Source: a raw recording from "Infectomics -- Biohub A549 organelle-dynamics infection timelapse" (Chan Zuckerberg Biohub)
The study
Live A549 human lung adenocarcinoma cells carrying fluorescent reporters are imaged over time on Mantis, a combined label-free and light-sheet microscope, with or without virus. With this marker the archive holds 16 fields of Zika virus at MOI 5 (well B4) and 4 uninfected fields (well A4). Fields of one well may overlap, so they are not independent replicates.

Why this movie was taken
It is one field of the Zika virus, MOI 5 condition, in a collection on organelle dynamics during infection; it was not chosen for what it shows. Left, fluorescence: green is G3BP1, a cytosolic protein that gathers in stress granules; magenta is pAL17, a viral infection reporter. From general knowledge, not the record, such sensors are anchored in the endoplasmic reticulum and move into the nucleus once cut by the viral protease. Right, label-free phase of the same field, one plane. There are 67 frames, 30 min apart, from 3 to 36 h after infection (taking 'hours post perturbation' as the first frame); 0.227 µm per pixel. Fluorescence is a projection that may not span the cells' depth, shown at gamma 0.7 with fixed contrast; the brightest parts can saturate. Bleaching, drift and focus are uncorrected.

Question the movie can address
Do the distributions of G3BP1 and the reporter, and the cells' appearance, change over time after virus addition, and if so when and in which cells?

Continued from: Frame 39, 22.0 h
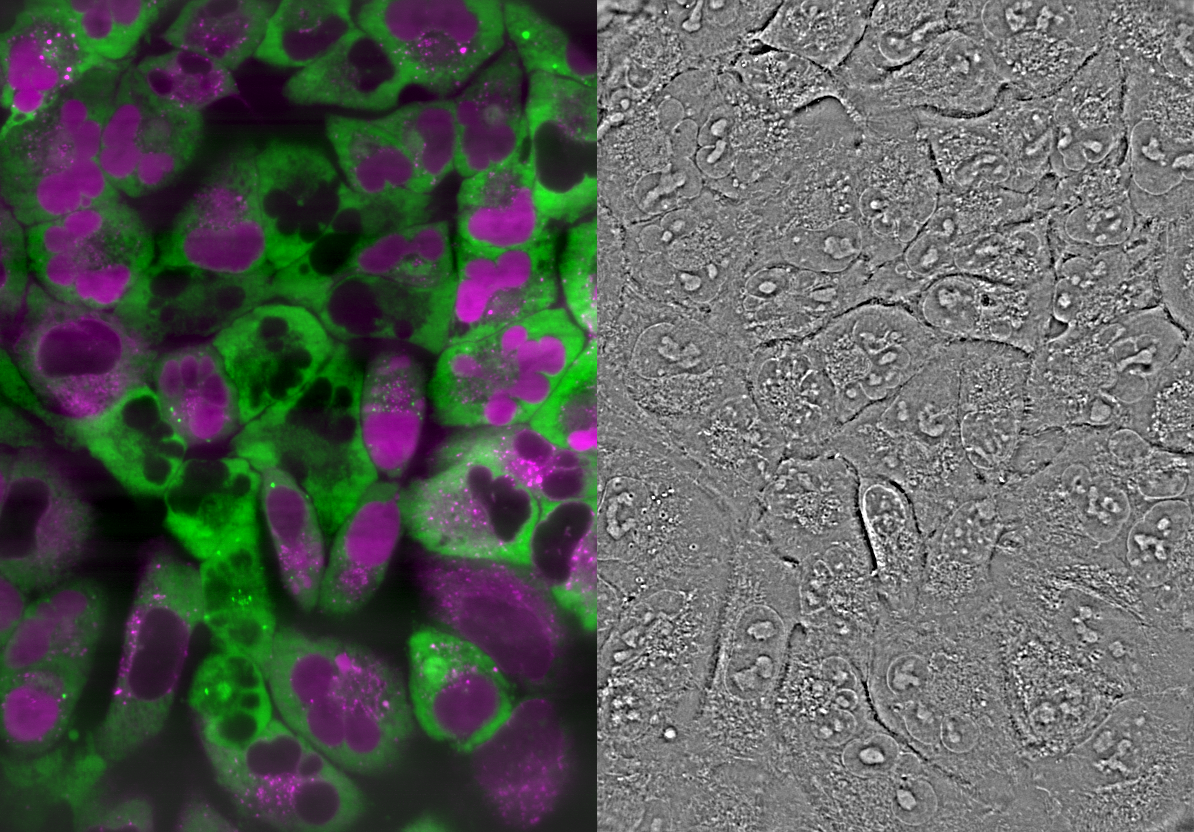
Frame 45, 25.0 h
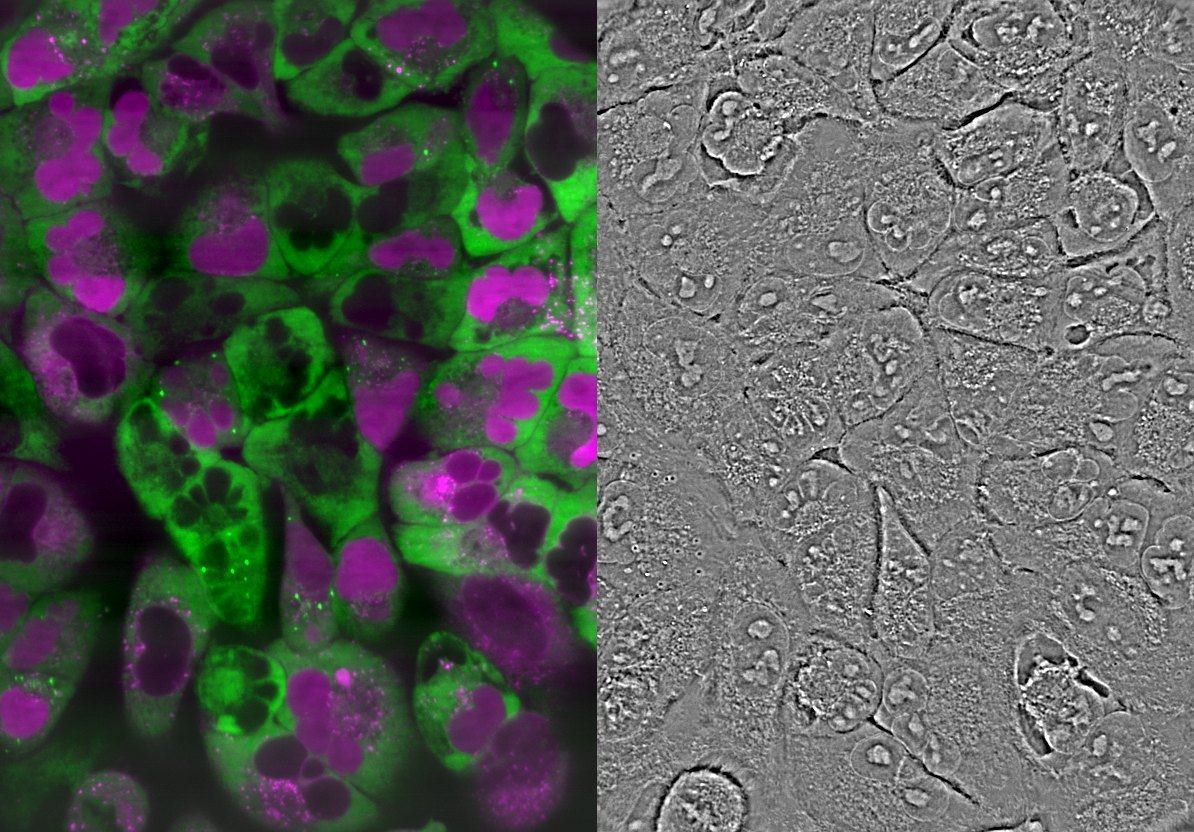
The sheet shifts from division towards contraction and probable injury, and no cell clearly completes mitosis in this interval. In the lower-right cell, the G3BP1 patch disperses by 24.5 h as G3BP1-free spaces open inside its edge; phase shows its body turning rough and pulling inward. Fluid-filled vacuoles would explain the spaces, and Zika causes such vacuolation in other cells, but separation from the surroundings could contribute. An upper-left cell and one near the right margin also contract around nuclei that still hold pAL17, arguing against mitosis.

The lower granule-bearing cell gathers G3BP1 into a dense mass by 23.0 h, then becomes compact and rough, so my earlier preference for reversible stress over terminal injury is weaker there. Its upper neighbour retains discrete dots, so recovery is incomplete. Sparse G3BP1 foci now persist in several pAL17-bearing cells, making small stress granules plausible. Nuclear pAL17 keeps rising in the upper-left multilobed cells and stays high at the right, although it dims in two spreading daughters. Most reporter-bearing nuclei measured now outshine their cytoplasm, so viral protease activity is the likeliest reading, with a minority of dark nuclei perhaps uninfected or later.

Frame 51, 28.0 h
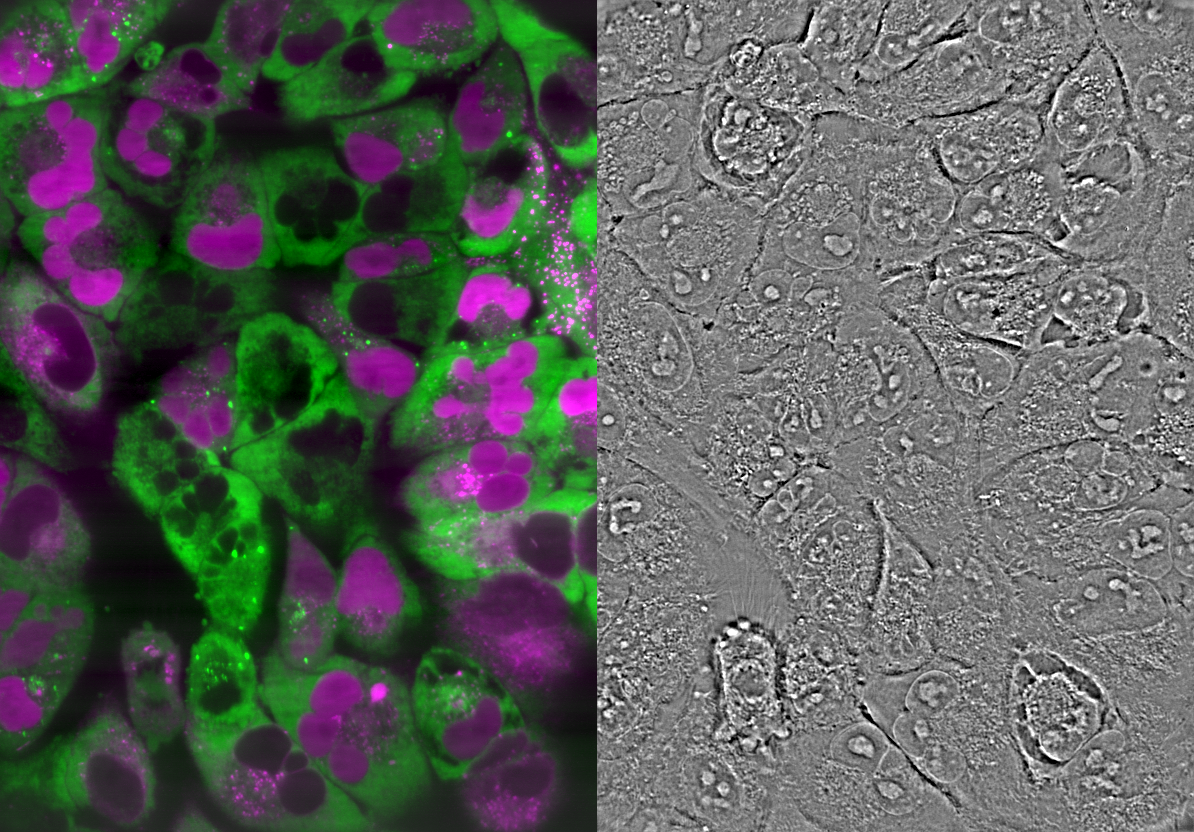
Several cells now bend their nuclei around a juxtanuclear compartment, a candidate sign of Zika replication. In the upper-centre, upper-left and right, pAL17-bright nuclei form deepening crescents around round, G3BP1-poor zones; one right-hand lobed nucleus becomes a smooth crescent by 28.0 h without dividing. In other cells, Zika builds ER replication membranes beside the nucleus (PMC13517270), which could indent it. A crowded centrosome-Golgi region could do the same, and earlier lobing followed mitosis, so that cause remains a guess. The same nuclei keep gaining pAL17 over these three hours, so the crescents appear in cells whose reporter has responded.

Injury stays patchy. The upper-left and lower-right contracted cells remain attached with pAL17 in their nuclei, while the lower granule-bearing cell shrinks further. Its upper neighbours keep G3BP1 foci. A lower-left cell contracts abruptly by 27.5 h and blebs at its ends by 28.0 h, so early apoptosis or mitosis is possible.

Near the lower-left edge, the cell rounded at 25.0 h is two rounded daughters by 25.5 h, and the one that stays in view re-spreads around a closed nucleus, so division had only paused in view. The puncta-rich cell at the right margin mainly spreads into view.

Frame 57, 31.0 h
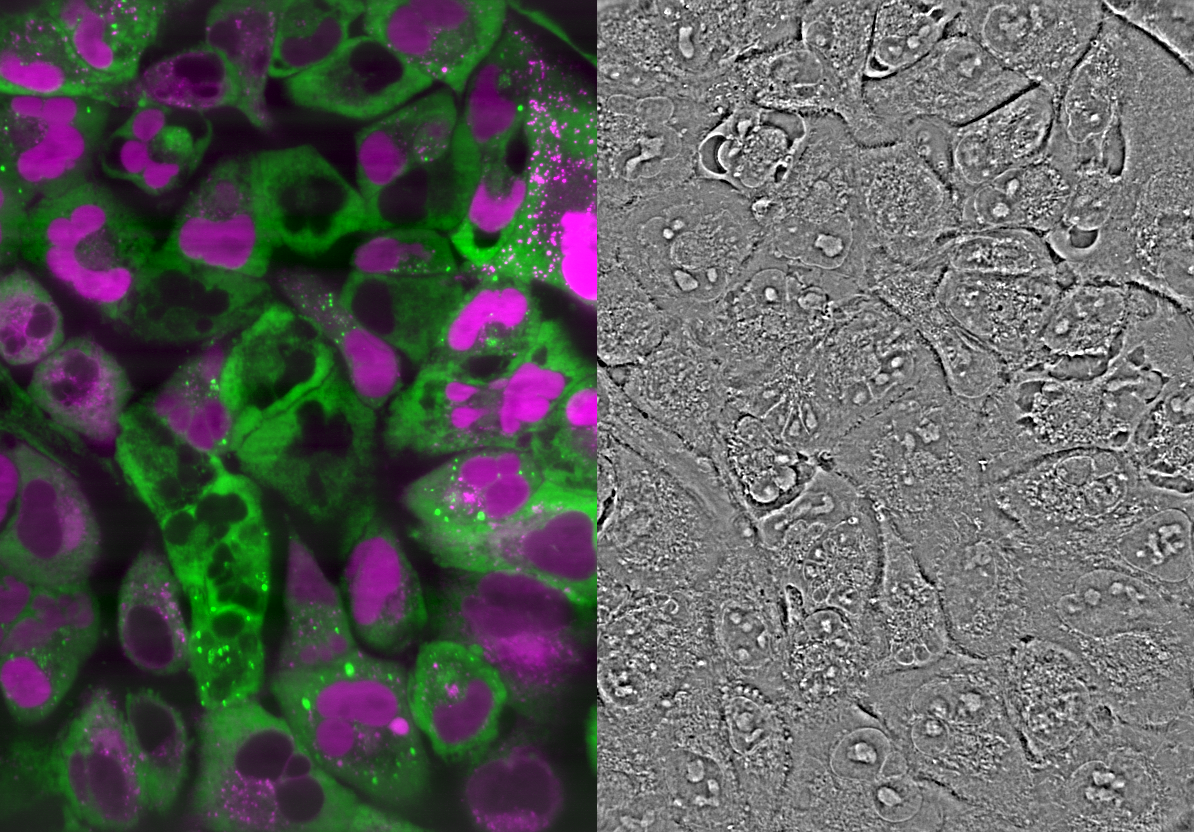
Division and stress now proceed side by side, and some apparent injury proves reversible. The blebbing lower-left cell becomes two rounded daughters by 28.5 h, which spread around closed nuclei, so it was in mitosis, not apoptosis. A left-margin cell loses its nuclear boundary at 30.0 h, rounds up and is two daughters by 31.0 h. The contracted lower-right cell re-spreads, its G3BP1-free spaces closing, which favours reversible contraction over terminal vacuolation.

Meanwhile G3BP1 foci brighten in several pAL17-bearing cells: below the lobed right-hand cell from 29.5 h, and in a lower-centre cell by 31.0 h. Small stress granules fit, perhaps from viral RNA activating PKR late in infection. In the lobed cell, G3BP1-poor spaces open from about 30.0 h, either vacuoles or gaps as its edge withdraws.

The nuclear crescents persist without consistent deepening, so the replication reading gains little. The very bright pAL17 nucleus at the right margin mostly moves into view, so it does not show new cleavage.

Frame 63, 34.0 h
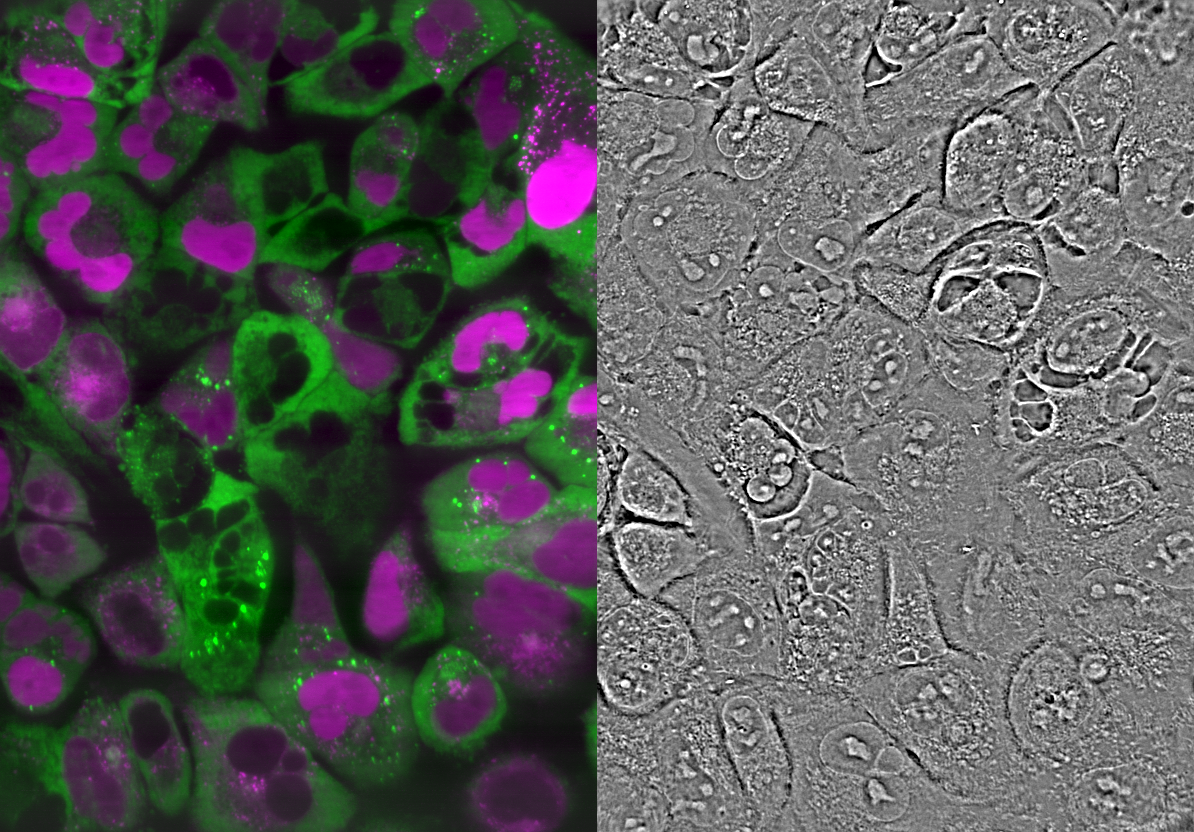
The sheet now combines division with G3BP1-free chambers that could be vacuoles or gaps between contracting cells. At the right, the lobed cell and the crescent-nucleus cell above it were separated by a clear boundary at 28.0 h. Chambers now lie between and around them, crossed by thin cytoplasmic strands, and by 34.0 h one G3BP1 rim encloses both sets of pAL17 nuclei. Swollen vacuoles, one cell wrapping the other, or tethers spanning gaps would each fit. Just above and to the left, two neighbours round into another shared outline, with one pAL17 nucleus pressed into a cap and similar spaces beside the central cytoplasm. Zika-driven vacuolation is possible, not proven.

A G3BP1-rich upper-centre cell divides between 31.0 and 32.5 h, but a left-margin cell stays round from 31.5 to 33.0 h before forming two daughters, perhaps because its spindle checkpoint was slow to clear. The contracted upper-left cell re-spreads, arguing against terminal injury.

G3BP1 foci multiply in the cell just above the elongated granule-bearing one, while coarse foci in a lower-centre cell give way to small dots, so condensation remains dynamic.

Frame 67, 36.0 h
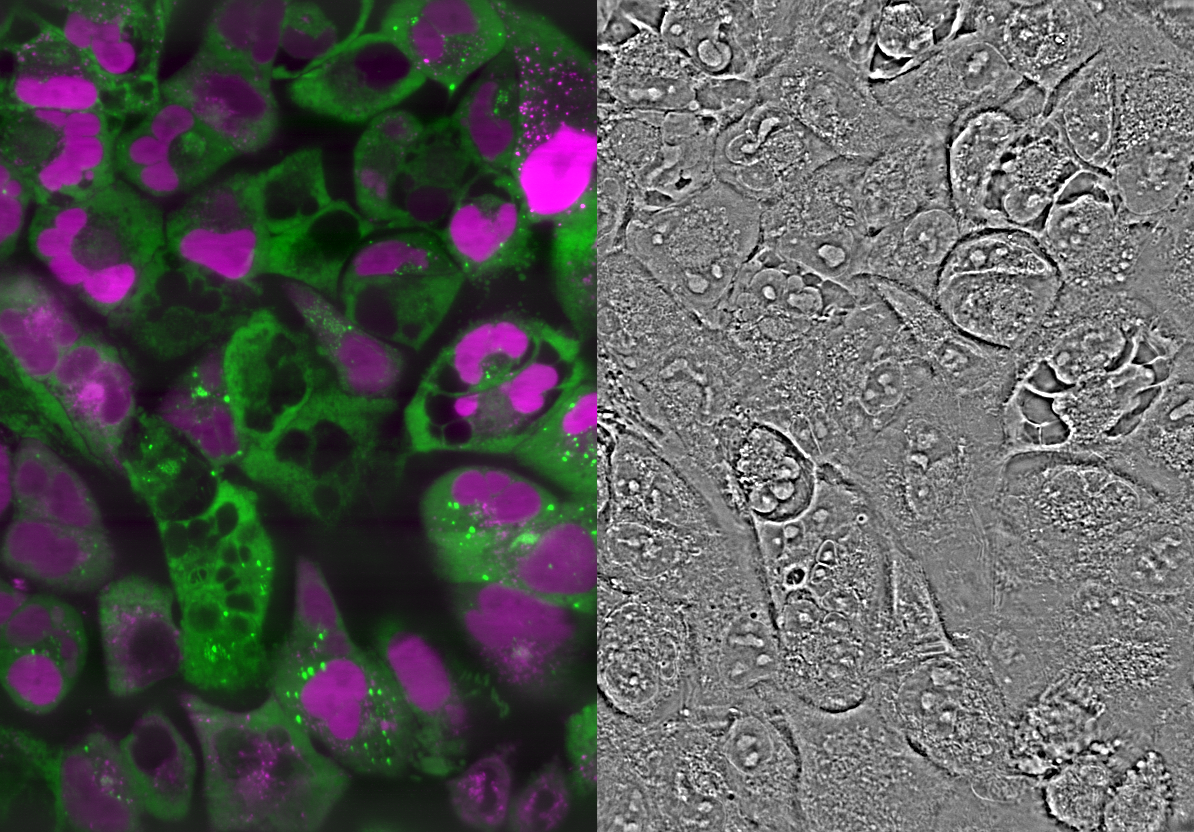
Death and division now occur side by side at the lower right. The dying cell is the one that gathered a G3BP1 patch, contracted at about 24.5 h and then re-spread, so that recovery did not last. It rounds and turns rough by 34.5 h. Its nuclear pAL17 and diffuse G3BP1 then fade, leaving a blebbed clump in phase by 36.0 h. This is the clearest death so far: probably apoptosis with late leakage, though lifting out of view could add to the fading. Its neighbour rounds smoothly by 35.0 h and is two daughters by 36.0 h.

The rounded upper-right pair loses most of its spaces in phase while a pAL17 nucleus stays capped over a round body. That favours one cell enclosing another, with gaps closing between them, over stable vacuoles. The lobed cell keeps its chambers.

G3BP1 foci coarsen again in the lower-centre cell, consistent with stress granules re-forming. In the upper-left and right-hand cells that responded earlier, nuclear pAL17 has levelled off and stays several times brighter than the cytoplasm. Uninfected fields filmed in parallel keep dark nuclei and few G3BP1 foci, so both changes go with virus addition; single deaths occur there too, so this one cannot be assigned to Zika.

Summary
Zika translates its genome at the ER, where its protease should free pAL17, if it is the usual sensor type, to enter nuclei; host stress kinases can stall translation and condense G3BP1. From 3 to about 11 h the cells migrate, close gaps and divide, with diffuse G3BP1 and mostly dim pAL17 nuclei beside cytoplasmic puncta.

One cell by the gap then fills its nucleus with pAL17, nearly doubling between 11 and 14 h while the G3BP1 haze over the nucleus falls. Others follow from about 14.5 h, including multilobed cells at the right and upper left that had divided hours before, and their cytoplasm later dims. Nuclei clearly brighter than their cytoplasm go from 4 of 25 measured at 15.5 h to 15 of 29 at 22 h, then stay at about half or more to 36 h.

G3BP1 foci appear from about 20 h in two pAL17-poor cells, partly reverse in one, then multiply in several pAL17-bearing cells to 36 h. Nuclear crescents are clear from 28 h, and chambers open in and between cells by 34 h. One cell that contracted at about 24.5 h and re-spread dies by 36 h, while others still divide.

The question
Largely answered for this field. Both distributions change, and four uninfected fields under the same display show neither change: from 22 h under one in ten of their nuclei outshine the cytoplasm, and their compact G3BP1 spots stay near background, while here spots rise from about 20 before 20 h to about 160 at 36 h. A second infected field shows both, with similar timing. The nuclear gain is therefore linked to virus addition, and its delay, spread from cell to cell and cytoplasmic loss fit protease cleavage; a comparable dengue sensor moved to nuclei from about 8 h (PMC9640912). It occurs in many, not all, reporter-bearing cells, and dark nuclei could be uninfected, late or poorly reporting. Division, lobed nuclei, fading puncta and single deaths also occur without virus. The limits are one well per condition, fields that may overlap, and no independent viral marker; pAL17-poor cells cannot report infection.

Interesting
1. pAL17-bright nuclei curve around G3BP1-poor zones, clearly in the upper left at 36 h. Replication compartments might indent them, though a centrosome-Golgi region or older lobing could too, and uninfected nuclei can also be notched. Confidence is moderate for the association, low for the cause. Stain for double-stranded RNA, NS3, ER and Golgi, and score nuclear indentation in both conditions.

2. Nuclei repeatedly emerge lobed from division, already by 7.5 h. Daughters in an uninfected field do so too, so lobing does not need the virus; it may be a trait of this line or an imaging-light effect. Confidence is high for the pattern, low for the mechanism. Image histone and lamin markers in uninfected cells under varied light doses.

3. G3BP1 foci multiply late, and shrink and coarsen again, although Zika is known to suppress stress granules; in one study about a tenth of infected cells held them (PMC6613768). Intermittent translation arrest is plausible; injury could also condense G3BP1, while overexpression alone did not do so in uninfected cells. Confidence is moderate for stress granules. Test cycloheximide dissolution, co-stain TIA1 and polyA RNA, and remove PKR.

